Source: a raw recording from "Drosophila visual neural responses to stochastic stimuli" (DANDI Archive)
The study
The authors change ion channel expression in single cell types of the fly motion-detection circuit and image neurons while flies view visual stimuli, to ask how input timing relates to speed tuning. T4 (light edges) and T5 (dark edges) are direction-selective; T4 receives excitation from Mi1 and Tm3 and inhibition from Mi4 and CT1.

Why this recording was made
It is one of many sessions. By its label it is a genetic control, a female carrying the Mi1 driver with no manipulation. T4 and T5 in the optic lobe of the living fly express GCaMP6f (brighter when calcium rises), imaged by two-photon at 930 nm. Left: fluorescence, fixed contrast. Right: dF/F against each pixel's 25th percentile in the clip, from -98.1% (black) to +595.1% (white). The clip covers 0 to 59.69 s in 195 frames, each averaging 4 raw frames, timed at the stated 13 Hz (the series header says 3 Hz, taken to be an error). Only the first 780 of 12,762 raw frames are included. The session included isolated bars, but the stimulus during this clip is not stored. Stored frames appear motion-corrected; black margins, jumps, horizontal stripes or uniform flicker may be artefacts. No bleaching correction; scale unknown; the view may be rotated or mirrored. The clip was not chosen for its content and may be uneventful.

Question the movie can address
Does T4/T5 calcium fluorescence change during this minute and, if so, where, when and how?

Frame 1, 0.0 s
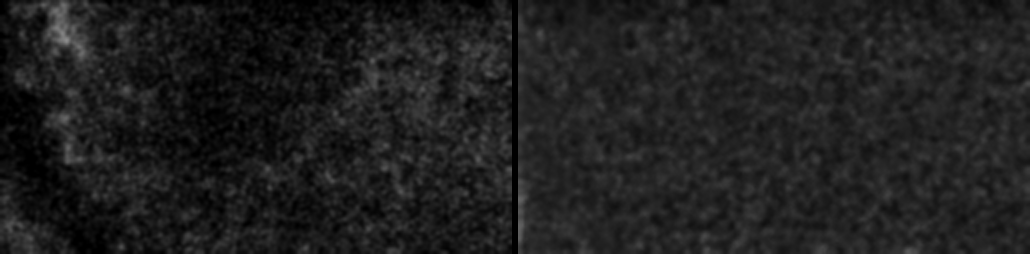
T4 and T5 neurons are resting near their calcium baseline. Their dF/F map is an almost uniform dark grey, which on this scale lies close to zero, and its fine mottling looks like photon noise rather than responding terminals.

From other work, T4 dendrites in medulla layer 10 and T5 dendrites in lobula layer 1 each pool inputs from neighbouring points in visual space. For T4, excitation from Mi1 and Tm3 meets inhibition from Mi4 and CT1. The relative timing and position of these inputs make the cell depolarise most for one direction of motion. Calcium then enters through voltage-gated channels and GCaMP6f brightens, with a lag of tenths of a second. Axons sort by preferred direction into four lobula plate layers, so a moving edge should excite only some layers, and a narrow bar only terminals viewing that part of space.

In this genetic control Mi1 is unmanipulated, so input timing should be normal, giving a reference for speed tuning. Resting GCaMP6f fluorescence is strongest in a patchy strip of neuropil beside a dark gap, and weaker across a broad region on the far side of a dimmer zone. These are probably T4/T5 arbors, but one frame cannot identify the layers, and baseline brightness also reflects expression and focus.

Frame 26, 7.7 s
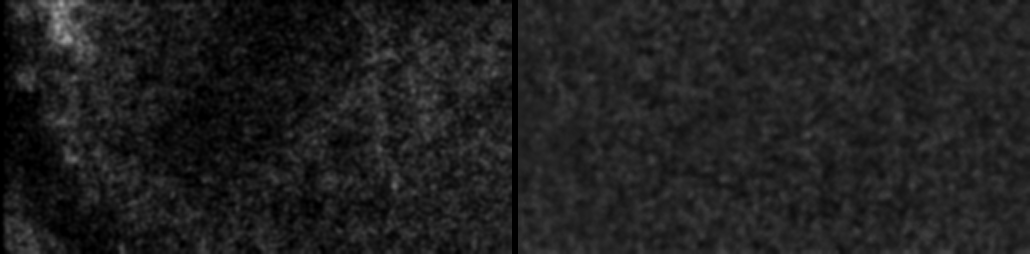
T4 and T5 stay near baseline through these first eight seconds, with no patch or layer of terminals brightening above the pixel noise in any frame. The strip beside the dark gap and the broader region opposite both keep their resting GCaMP6f pattern, so these differences probably reflect how densely labelled arbors fill the neuropil rather than passing activity. A repeated flicker in dF/F along one extreme edge, as strong at 2.2 s as at 1.2 s, is best explained by motion correction moving that margin in and out of view, not by calcium entry.

The quiet fits direction-selective cells that lack preferred motion in their receptive fields: from other work, T4 and T5 respond little to static or uniform scenes. Background light is steady too, even in the empty gap, so nothing hints that the screen changes brightness. Without the stimulus record, a stimulus elsewhere in visual space is still possible, and weak responses could be buried in the noise.

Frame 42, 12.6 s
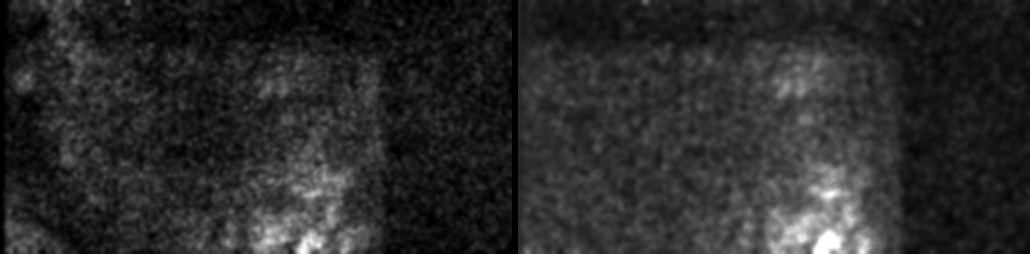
T4 and T5 leave baseline during this interval, and by its end calcium is travelling across the labelled neuropil as one front. Two narrow, roughly parallel bands in the broad region far from the dark gap are faintly bright by 8.3 s, break into patches by 10.2 s and have largely faded by 11.1 s. Terminals in selected lobula plate layers could give this pattern, but the layers cannot be identified here.

At 11.1 s one stretch of the strip beside the gap responds strongly. The peak then passes along the strip (11.4 to 11.7 s), along the margin of the dimmer zone (12.0 to 12.3 s) and towards the broad region by 12.6 s, at a steady pace. Resting landmarks hold still through 12.3 s, and although displaced raw frames are mixed in at 12.6 s, the intense patch lies where the front was heading. T4/T5 terminals are retinotopic (PMC8769539), so an edge is probably sweeping successive receptive fields.

Background light also rises from about 8 s in tissue and empty gap alike, as stray light from a brightening screen would. That hints at a light edge and so at T4.

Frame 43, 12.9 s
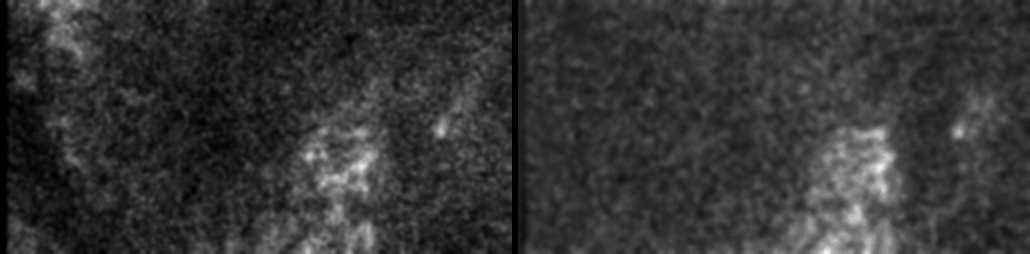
The calcium front has now moved into the broad region far from the dark gap, while T4 and T5 arbors in the strip have fallen back close to background. A dense, mottled cluster fills part of the region just ahead of the intense patch of 12.6 s, on the line the peak has followed since 11.1 s. It is therefore probably the next group of retinotopic neighbours rather than the same arbors displaced, and landmarks beside the gap are back in place. Several bright puncta inside the cluster are probably neighbouring axon terminals or dendrites with calcium channels open or only recently closed, since GCaMP6f decays over tenths of a second.

Passage from strip to cluster has taken about 1.8 s, and arbors behind the front are already dimming, as expected of cells that respond only while motion crosses their receptive fields. A smaller spot and faint strand are active at the same time beyond a quiet zone, so they may belong to another layer or simply to a separate patch of labelled arbors. The faint rise everywhere else, gap included, is probably stray light from the screen.

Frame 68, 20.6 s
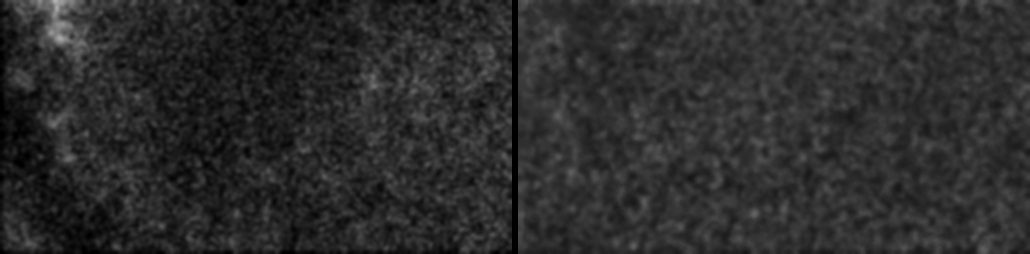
The front ends, T4 and T5 arbors clear their calcium, and the neuropil returns to rest. The dense cluster shrinks to a compact column on its far side by 13.5 s and has lost its dF/F signal by 14.2 s, so its calcium channels must have closed and pumps and buffers removed the calcium within about 1.3 s, a plausible time for GCaMP6f decay. Beyond the former quiet zone a spot at the field border rises from 13.2 s, is strongest near 14.5 s, and fades in place by about 16 s.

These outer arbors were active after the cluster fell silent, which suggests two groups with different timing. They could be terminals in different layers, or retinotopic neighbours recruited in turn by a moving edge.

From 16.6 to 20.6 s no arbor responds, yet dF/F stays roughly a third above its starting level everywhere. Dim tissue, bright tissue and the empty gap gain the same amount of signal, so this is stray light, probably from a screen that stays bright. Steady light without motion evidently does not drive these cells, which fits direction-selective detectors.

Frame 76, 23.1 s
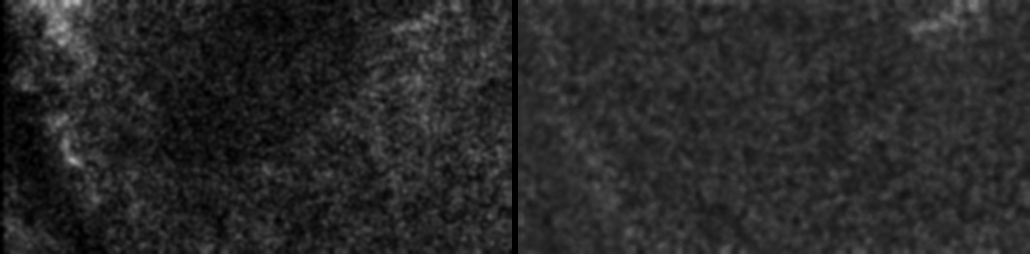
A small group of T4 or T5 arbors takes up calcium again while most of the labelled neuropil stays at rest. A short, oblique strand at the field border, within the broad region far from the dark gap, rises above noise by 21.8 s. It peaks at 22.5 to 22.8 s with a bright spot at one end, and by 23.1 s that spot has dimmed while the strand remains lit along its length. Lasting over a second in nearly one place, this is probably sustained or repeated calcium entry rather than one brief event, perhaps as motion drives neighbouring cells in turn. Unlike the flicker at the opposite margin during the first seconds, it follows a discrete structure also visible in raw fluorescence, and resting landmarks hold still, so drifting tissue is unlikely.

The response is much smaller than the cluster at 12.9 s, but more of it may lie outside the field. Background light starts to fall over the same seconds, in the gap as well as in tissue, which hints at a dark edge and so at T5. At 23.1 s the strip beside the gap also brightens along a faint line, still weak.

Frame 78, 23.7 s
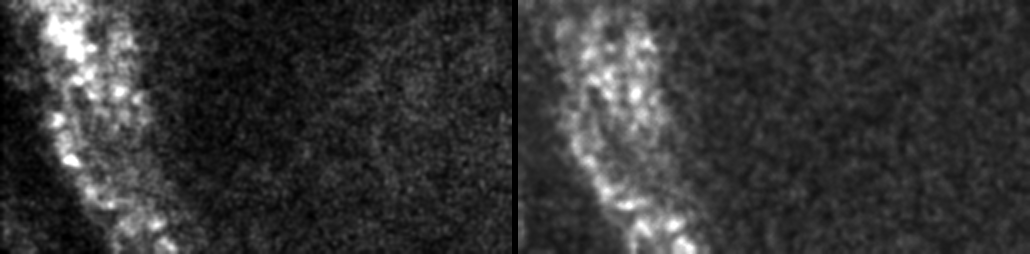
T4 or T5 arbors in the strip beside the dark gap take up calcium in a strong, widespread response, while the strand across the field loses its signal by 23.4 s. At 23.4 s dF/F is highest along a narrow line bordering the gap. By 23.7 s arbors farther along the strip have brightened, and a second band of puncta has joined on the side away from the gap. Landmark puncta in raw fluorescence stay in place, so calcium entry explains this far better than movement, and the faint line at 23.1 s was probably its onset.

The active zone is therefore widening away from the gap, the same direction in which the peak crossed from strip to broad region after 11.1 s. An edge or bar crossing successive receptive fields would do this. The later band could instead be a neighbouring lobula plate layer with another preferred direction, since layers remain unidentified. Background light keeps falling, as it would if a dark edge were covering the screen, so T5 cells are the likelier responders here, whereas the earlier front came as the light rose.

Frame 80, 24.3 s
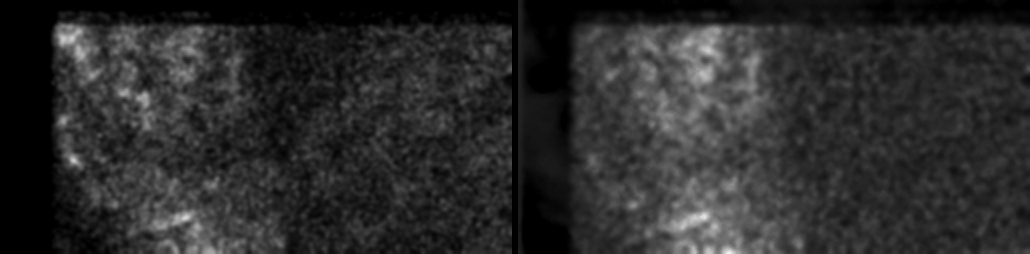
The calcium front leaves the strip beside the dark gap and enters the dimmer zone, recruiting T4 or T5 arbors that were almost invisible at rest. At 24.0 s the strip's mean dF/F has dropped by about a third from 23.7 s, while that of the dimmer zone has roughly doubled, and by 24.3 s the dimmer zone carries most of the response. Resting landmarks at the gap border have not moved at 24.0 s, so this widening away from the gap is real calcium entry. Arbors at the gap border are dimming behind it, as expected if a moving edge has already passed their receptive fields.

At 24.3 s the blur and empty margins show that displaced raw frames were averaged, which smears puncta and lowers their peak, so the drop in single puncta cannot all be read as calcium clearance. The front as a whole still lies on the line set by the frames before. The oblique streak along the way probably marks arbors active as the edge crosses their part of visual space. The broad region opposite shows no clear response yet.

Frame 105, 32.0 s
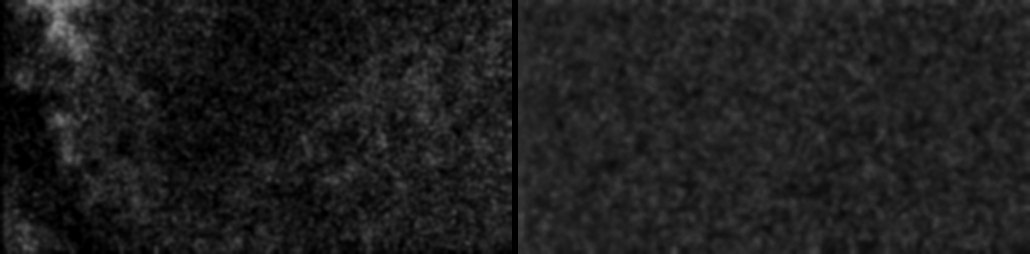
The calcium front completes its crossing through T4 or T5 arbors in the broad region far from the dark gap, and then the whole labelled neuropil returns to rest. It spans the dimmer zone at 24.6 s and brightens the near side of the broad region at 24.9 s. By 25.5 s calcium is highest along a narrow band with an oblique tail, while the strip keeps only a faint line. By 26.8 s the band has cleared, leaving a weak signal at the field border, and from 28.3 to 32.0 s dF/F shows only noise. A lone punctum at 29.5 s lasts one frame and is probably noise.

Strip, dimmer zone and broad region are thus recruited in order within about 2.2 s, at a steady pace. The first front took the same direction and nearly the same time 12.3 s earlier, through partly different arbors, which fits one retinotopic map swept twice by a repeated stimulus. The first came as background light rose and this one as it fell back to its opening level. A light edge driving T4, then a dark edge driving T5, would give that pair.

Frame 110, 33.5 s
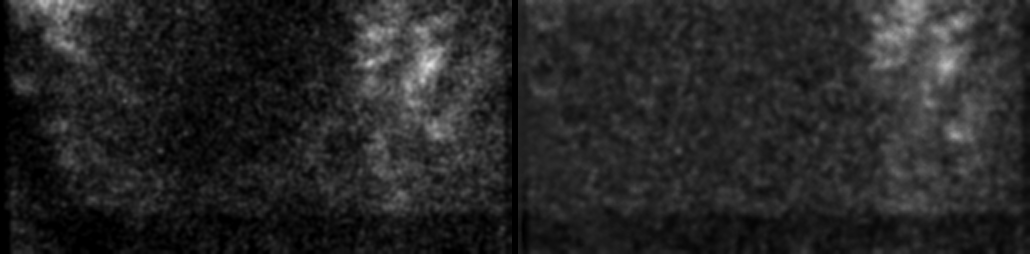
T4 or T5 arbors in the broad region far from the dark gap start a new response after about five seconds of rest. A weak patch at the field border rises above noise at 32.9 s, faint signal appears farther into the region at 33.2 s, and by 33.5 s a cluster of puncta is bright in both raw fluorescence and dF/F. Such a steep rise within one sampled frame suggests many arbors opening calcium channels nearly together, probably as motion reaches their receptive fields. The strip beside the gap shows no clear dF/F response, so recruitment remains regional.

The dark, straight-edged margin at 33.5 s shows that displaced raw frames were mixed in, so the position and spread of individual puncta are uncertain. Movement alone is a weaker explanation for so large a signal, but some could be bright tissue carried into view.

Onset comes about 11 s after the border strand at 21.8 s, which supports a repeating stimulus, though the interval is not exact and the pattern differs. A strip response following within seconds would strengthen that reading.

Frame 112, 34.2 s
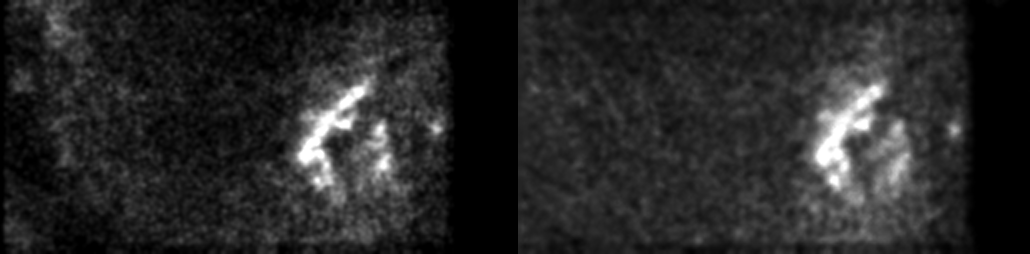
T4 or T5 arbors in the broad region far from the dark gap now reach one of their strongest calcium responses in the clip, and the peak passes from one group to its neighbour. At 33.8 s a short band toward the field border is brightest, beside a patchy oblique band. By 34.2 s the first has dimmed but persists, while the oblique band has filled in, grown a bright bent end and reached the top of the dF/F scale.

The margins show that the brain or its registration shifted, but a border punctum and strip landmarks hold nearly still between these two frames, so this handoff is probably real calcium dynamics. A change in focal depth remains possible. Motion crossing successive receptive fields could recruit the bands in turn, or they could be layers with different preferred directions.

The 33.5 s cluster cannot be matched to these bands, so its spread remains untraceable. The strip stays near baseline, so the predicted repeat of its response is untested so far.

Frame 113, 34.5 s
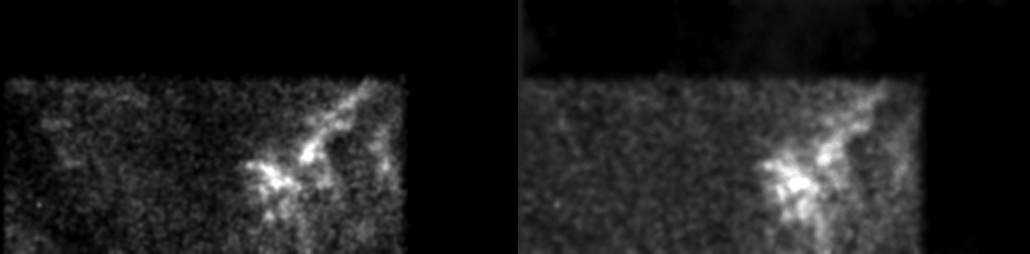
T4 or T5 arbors deeper in the broad region now hold the highest calcium, as the response passes on again to neighbours farther from the field border. The oblique band falls from the top of the dF/F scale to a moderate level within 0.3 s, keeping one bright end. Just beyond that end, a branching cluster lights up where the neuropil was near baseline at 34.2 s.

The brain or its registration has jumped a long way, losing tissue from view, yet the band and its small side spur stay almost in place. The new cluster is therefore probably real calcium entry, though such a jump could also change focal depth and add to both the rise and the dimming.

Border band, oblique band, then cluster in 0.7 s fits an edge or bar crossing successive receptive fields, although successive layers remain possible. The part of the strip still in view shows no clear response.

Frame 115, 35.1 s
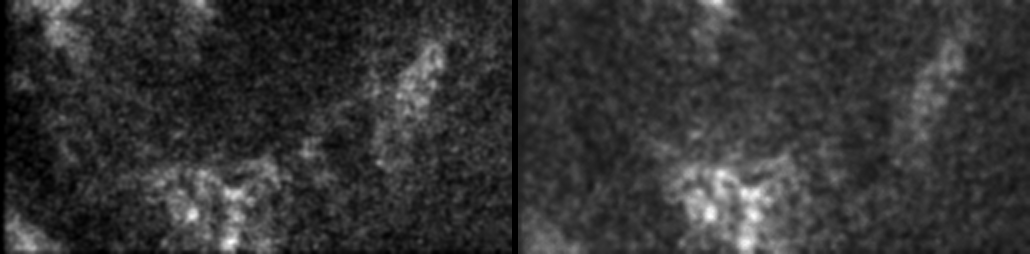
T4 or T5 arbors still farther from the first-active border band now carry the response, while those that fired earlier return toward baseline. By 34.8 s the oblique band has lost most of its dF/F and the cluster beyond it has intensified, brightest on its far side. By 35.1 s the band is near noise and the near part of the cluster is a faint arch. The remaining signal sits in two weaker groups of puncta farther on, so calcium is probably clearing behind the advance.

The stub at the band's end holds its place as the empty margins vanish, so simple sideways drift cannot explain the advance, though focal depth may have changed. This continued order favours retinotopic recruitment by a moving edge or bar over a switch between layers.

With the lost tissue back in view, arbors in a patch at the field's edge and a diffuse band also show raised dF/F, of unknown onset. The strip beside the gap is bright in raw fluorescence but shows no clear dF/F response.

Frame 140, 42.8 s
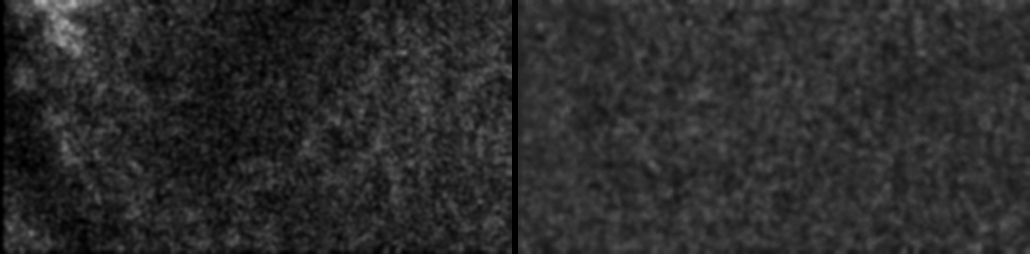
The calcium front now reaches T4 or T5 arbors in the strip beside the dark gap, completing a passage that began at the field border of the broad region. By 35.4 s the peak has left the groups of puncta seen at 35.1 s and entered the strip, and at 35.7 s one stretch of the strip holds the strongest response. That stretch loses half its signal by 36.0 s and is near background by 36.6 s. The front has crossed from broad region to strip in about 2.3 s at a steady pace, the reverse of the fronts near 11 and 23 s, as expected if an edge now moves the other way through the same retinotopic map. Background light rose between about 33 and 36 s, so a light edge and T4 cells are likely.

The diffuse band fades by 36.0 s. A compact group within roughly its far end then brightens from 36.9 s, peaks at 37.2 s and is gone by 38.8 s, probably a second calcium entry driven by a different part of the stimulus. Through 42.8 s no arbor responds while the background stays bright, so steady light again fails to drive these cells.

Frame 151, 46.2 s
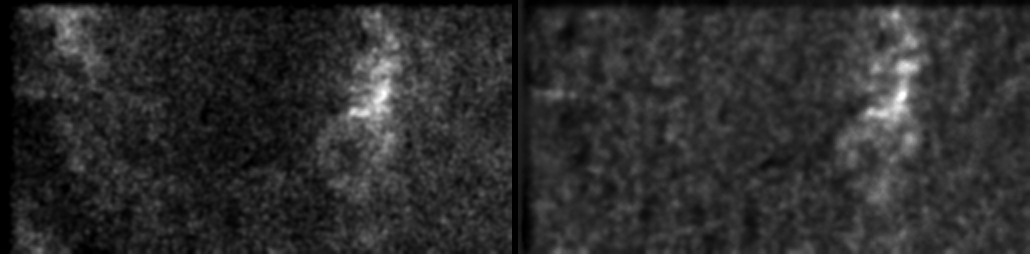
T4 or T5 arbors in the broad region far from the dark gap break about seven seconds of rest with a strong, regional calcium response. Through 45.5 s no arbor stands above the raised background. At 45.8 s a band along the region's side nearest the dimmer zone brightens almost as a whole. By 46.2 s it is irregular and brighter in both raw fluorescence and dF/F, most intense at a bend, with weaker arbors looping beyond it. Many arbors therefore opened calcium channels within about 0.3 s, as they would if an edge lying along the band reached their receptive fields together.

The empty margins at 46.2 s show movement or re-registration, but the band was already bright in an undisplaced view at 45.8 s, so displacement is a poor explanation. The strip shows no clear response.

This onset follows those near 8.3, 21.8 and 32.9 s by intervals of roughly 11 to 13 s, strengthening the case for a repeating stimulus, although the active arbors differ between rounds. Background light has begun to fall, so a dark edge and T5 cells are plausible.

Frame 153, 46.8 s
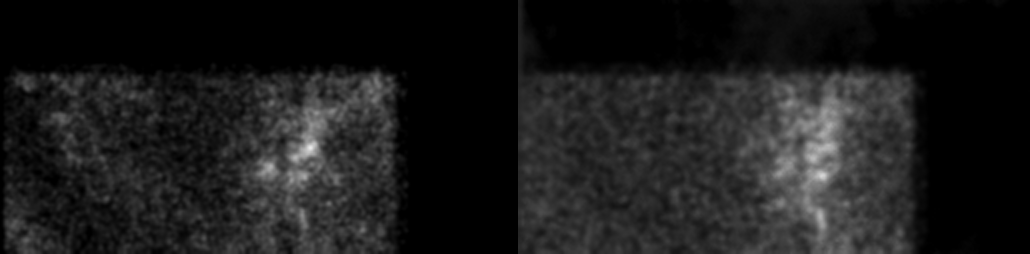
T4 or T5 arbors in the broad region far from the dark gap keep a high calcium load, but the peak passes from the bend to its neighbours. By 46.5 s the bend has fallen to a moderate dF/F level, while the near side of the faint loop beyond it has become brightest. The brain or its registration has shifted, but the strip's landmarks move by about the same amount as the bend, so this handoff is probably real calcium dynamics, although a change in focal depth remains possible.

At 46.8 s the loop's arbors probably still hold calcium. A patch nearer the dimmer zone and a thin strand farther on also stand out, perhaps newly recruited. The two side-by-side dF/F bands may be one group doubled by averaging displaced raw frames, given the large empty margins.

The handoff fits motion crossing successive receptive fields, as near 34 s, though switching between layers remains possible. The visible strip shows no clear response, so recruitment stays regional.

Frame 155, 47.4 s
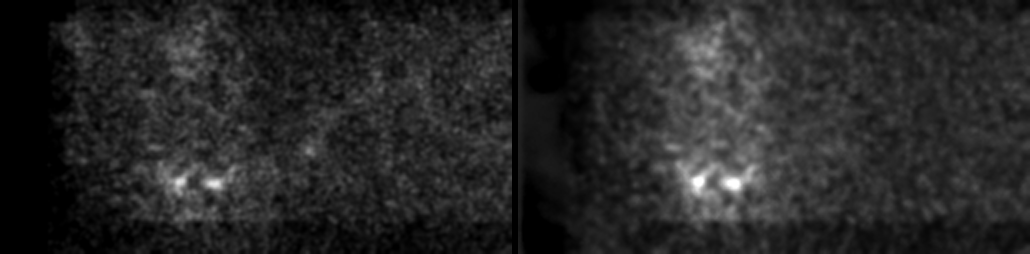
The calcium front is crossing the dimmer zone between the broad region and the strip, recruiting T4 or T5 arbors there in turn. At 47.1 s arched strands and several puncta are active with moderate dF/F. By 47.4 s the strongest calcium is concentrated in two neighbouring puncta closer to the strip, near the top of the dF/F scale, with short processes beside them and weaker arbors in line with them across the zone. The two puncta could be adjacent terminals or branches of one cell, peaking as motion crosses their shared receptive field.

The patches active at 46.8 s have lost almost all their dF/F by 47.4 s, as expected if their calcium is clearing behind the front. Overlapping image borders at 47.1 s show that displaced raw frames were averaged, so the shape of single arbors is unreliable. The travel itself is steady from 45.8 s onward, which failed registration would hardly produce, and it heads from broad region to strip, as the front near 34 to 36 s did. An edge moving through successive receptive fields remains the best explanation.

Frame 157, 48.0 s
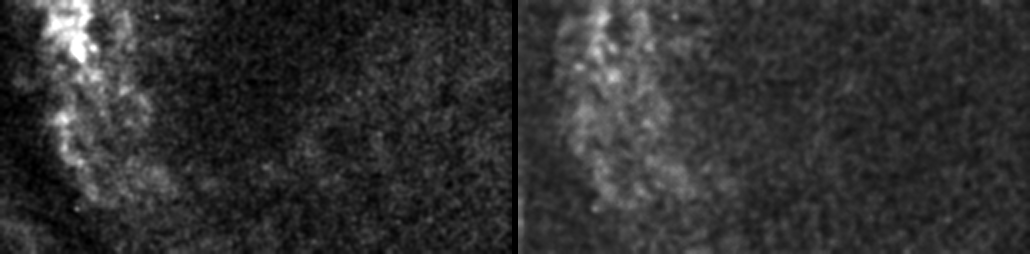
The calcium front arrives in the strip beside the dark gap, and T4 or T5 arbors there hold raised calcium along much of its visible length, while the broad region opposite is near baseline. At 47.7 s activity sits in separate patches in the band away from the gap. By 48.0 s it has spread to the gap-border band as well, so the front reaches the arbors nearest the gap last, the reverse of the order at 23.4 to 23.7 s. The very bright tissue at one end owes much to high resting fluorescence, since its dF/F is only moderate.

The two intense puncta of 47.4 s have lost their peak by 47.7 s, as expected once the edge has passed. The view is back in register in both frames and resting landmarks are in place, so movement adds little to this rise.

The crossing from broad region to strip took about 2.2 s. Background light falls meanwhile, as during the 23 s front, so a dark edge moving the opposite way, driving T5, is the likely cause. Two directions of travel through one map again favour retinotopic recruitment.

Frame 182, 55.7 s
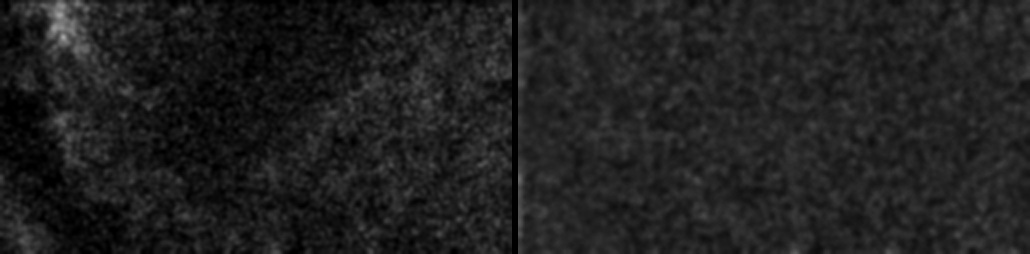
T4 or T5 arbors in the strip beside the dark gap clear most of their calcium within 1.2 s, and the labelled neuropil then rests. At 48.3 s the remaining response is strongest along the gap border, where the front ended, and its dF/F above background falls to about a third of its 48.0 s level by 48.6 s and an eighth by 49.2 s. Closed calcium channels, calcium pumping and GCaMP6f releasing its calcium would give such a fall. The diffuse dF/F that lingers at 49.2 s is partly stray light, since the background returns to its opening level only near 51 s. From then to 55.7 s the arbors show only noise.

The second band, away from the gap, almost vanishes in raw fluorescence at rest, so its arbors are visible mainly when active.

Nothing answers in the broad region afterwards, as expected if the edge had already crossed the receptive fields viewed there before reaching the strip. The lasting quiet, now under a dim background, again resembles a pause between presentations, when these cells probably lack effective motion.

